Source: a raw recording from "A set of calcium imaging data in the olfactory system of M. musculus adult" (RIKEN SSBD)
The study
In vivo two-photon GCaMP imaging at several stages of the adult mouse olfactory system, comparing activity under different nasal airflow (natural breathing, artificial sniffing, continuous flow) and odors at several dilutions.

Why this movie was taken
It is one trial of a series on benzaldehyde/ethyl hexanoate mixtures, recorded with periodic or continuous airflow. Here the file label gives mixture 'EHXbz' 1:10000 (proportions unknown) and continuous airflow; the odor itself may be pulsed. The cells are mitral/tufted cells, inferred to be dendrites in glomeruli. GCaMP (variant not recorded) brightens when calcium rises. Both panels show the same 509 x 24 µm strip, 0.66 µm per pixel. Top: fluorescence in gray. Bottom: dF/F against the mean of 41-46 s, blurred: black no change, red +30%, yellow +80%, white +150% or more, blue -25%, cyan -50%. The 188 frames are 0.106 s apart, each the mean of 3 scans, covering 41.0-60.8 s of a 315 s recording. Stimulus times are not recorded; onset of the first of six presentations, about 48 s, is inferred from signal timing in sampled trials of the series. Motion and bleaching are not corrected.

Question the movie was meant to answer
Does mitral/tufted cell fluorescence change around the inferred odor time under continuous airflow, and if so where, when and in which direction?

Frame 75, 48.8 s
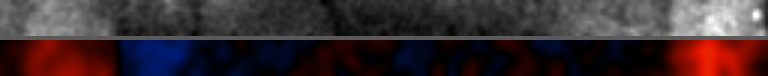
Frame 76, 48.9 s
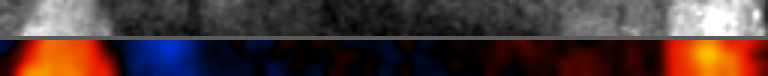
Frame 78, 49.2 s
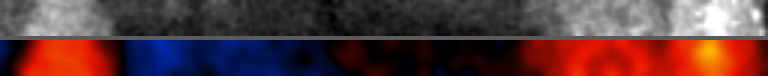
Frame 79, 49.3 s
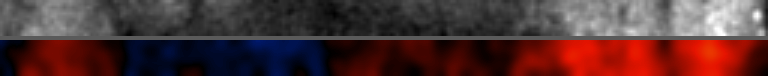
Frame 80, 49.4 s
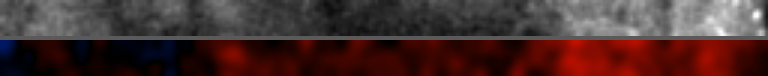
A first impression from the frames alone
Two distant units burst together twice, about 0.64 s apart, without imposed sniffing. Both units rise together from 48.8 s, nearly collapse by 49.4 s, rise again together at 49.6 s and are quiet by 50.1 s. No third joint burst of similar size appears. The summary reports the same gap in two other trials, one of them with periodic airflow. Sensory neurons are pressure-sensitive and odor delivery can fluctuate, so a shared peripheral pace is the simplest inference. A bulb-wide or feedback rhythm that damps after one cycle would be more novel.

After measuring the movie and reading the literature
Two odor bursts, probably two odor pulses
Two distant zones of a mouse's olfactory bulb light up together twice, about 0.6 s apart, in all three odor trials checked; because no delivery record exists the cause is untested, but two odor pulses at the artificial-sniff pace fit better than a rhythm made by the brain.

No record of odor, pressure or valve timing came with these files, so what follows settles what was seen, not what caused it.

Two patches of presumed mitral/tufted dendrites at opposite ends of the strip brighten together twice. The left reaches +130% at 49.04 s, falls almost to rest and reaches +94% at 49.65 s; the right follows with a shallower trough. The spacing is 0.61-0.64 s, and no other joint event occurs in the clip. The image hardly moves, no frames repeat and a neighbouring patch dims meanwhile. The right patch clips the display (27% of pixels at its peak), so its heights are minimums; the left does not. Scan averaging blurs timing but cannot make such a split.

The pair recurs in 3 of 3 trials, always six frames apart: two with continuous air, one periodic. It is 2 of 6 regions: one dips twice, one fires once and others are delayed. These are single presentations of one strip.

In the periodic trial clean air drives all six regions at 0.60 s per cycle, and the left patch's odor bursts fall within 0.02 s of the expected air-driven peaks. Continuous air shows that pace in none of 12 region-trials clearly and one marginally, yet the odor response fills the same window and divides in two. Odor delivered in two pulses is the simplest inference, about 70%.

Some measurements disagree. The right patch misses its expected air peaks by 0.08-0.13 s. All four continuous intervals lie slightly above 0.60 s, and the right patch's periodic interval lies below it. These are sub-frame differences, but they leave room for an accidental odor or flow ripple, about 17%.

An internal rhythm that rings and decays fits poorly. From the first two bursts, the left patch's third should have reached +68% and +214% in the two continuous trials; +10% and +25% were seen. A rhythm that ends with the odor is not excluded, and one other region shows smaller third rises in two trials.

The first reader's observation stands, and its preferred peripheral pace is favoured but untested. Its pressure-sensing part has no support here outside the odor.

The nearest paper opened shows mitral/tufted cells following pulsed odor; plume-following is also known, and continuous clean air gives no slow rhythm in rats. Little is left as new. The probable source, Iwata et al. 2017, could not be read; its Methods should say whether odor was pulsed.

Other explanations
1. Unintended odor or airflow fluctuation during one odor step (valve switching, flow change): about 17%. For: same predictions; no odor trace; intervals not exactly 0.60 s. Against: near-match to the sniff period and repetition in 2 of 2 continuous trials, though a fixed rig could also repeat.
2. Bulb-intrinsic or feedback rhythm started by odor: about 8%. For: antiphase dips in B in 2 of 2 continuous trials, C's peak between bursts, intervals longer than 0.60 s. Against: geometric decay predicted third bursts in A of +68% (main) and +214% (_5), against +10% and +25% seen; F agrees (+64% and +38% predicted, +4% and -7% seen) but its heights are clipped. So simple geometric damping is rejected in 2 of 2 continuous trials; a rhythm cut off at odor end is not. Region D does show a third, smaller rise in trials _8 (+43%, 50.65 s) and _5 (+29%, 50.54 s), which 'ends after two' does not cover. In rats, continuous deodorised nasal air gave no slow field rhythm; odor was not part of that test.
3. ON and OFF responses to one step of about 0.6 s: about 4%. Against: same two units, near-identical shape; not excluded.
4. Motion, light leak, repeated frames, clipping or 'Con' mislabelled: about 1% together.

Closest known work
Nearest: PMC9145232, opened: mouse mitral/tufted membrane potential follows odor pulses at 2 and 20 Hz, mixtures included; same principle; differs in electrophysiology, natural breathing, known odor pulses. Left as new: only that the same two units pair up twice under continuous air in this strip, 2 of 2 trials. 
PMC8127944, opened: glomerular mitral/tufted calcium follows odor plumes; awake sniffing, wide field. 
PMC3027679, opened: rat; continuous deodorised air gives no slow rhythm, rhythmic air imposes one; no pulsed odor in the passages read. 
PMC6597857, opened: artificial inhalation drives time-locked excitation and suppression in two-photon calcium imaging; single inhalations at 0.25 Hz. 
PMC13116878, opened: cites Iwata 2017 on airflow responses; no two-burst result in the passages read. 
Iwata 2017: not available, not opened.

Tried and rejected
Residual 1.67 Hz drive under continuous air: 11 of 12 region-trials below threshold, 1 marginal; the same test finds 6 of 6 in the periodic control. 
Geometrically damped rhythm: third burst absent in A and F, though D has smaller later rises in two trials. 
Image motion: below 0.1 pixel SD, no consistent frequency. 
Global light change: B dims in the same frames. 
Bulb-wide burst: not supported; 2 of 6 regions burst together. 
Raw-data handling: 3-scan averaging at 0.106 s cannot create a split with a several-frame trough, but limits timing and would hide faster structure; blur does not join units about 430 µm apart; 8-bit clipping affects F's heights only; the excerpt shows one of six presentations (inference). 
Invalid measure: half-height interval for F in the periodic trial, because its bursts do not separate at half height. 
All ten searches used; a check returned nothing relevant.

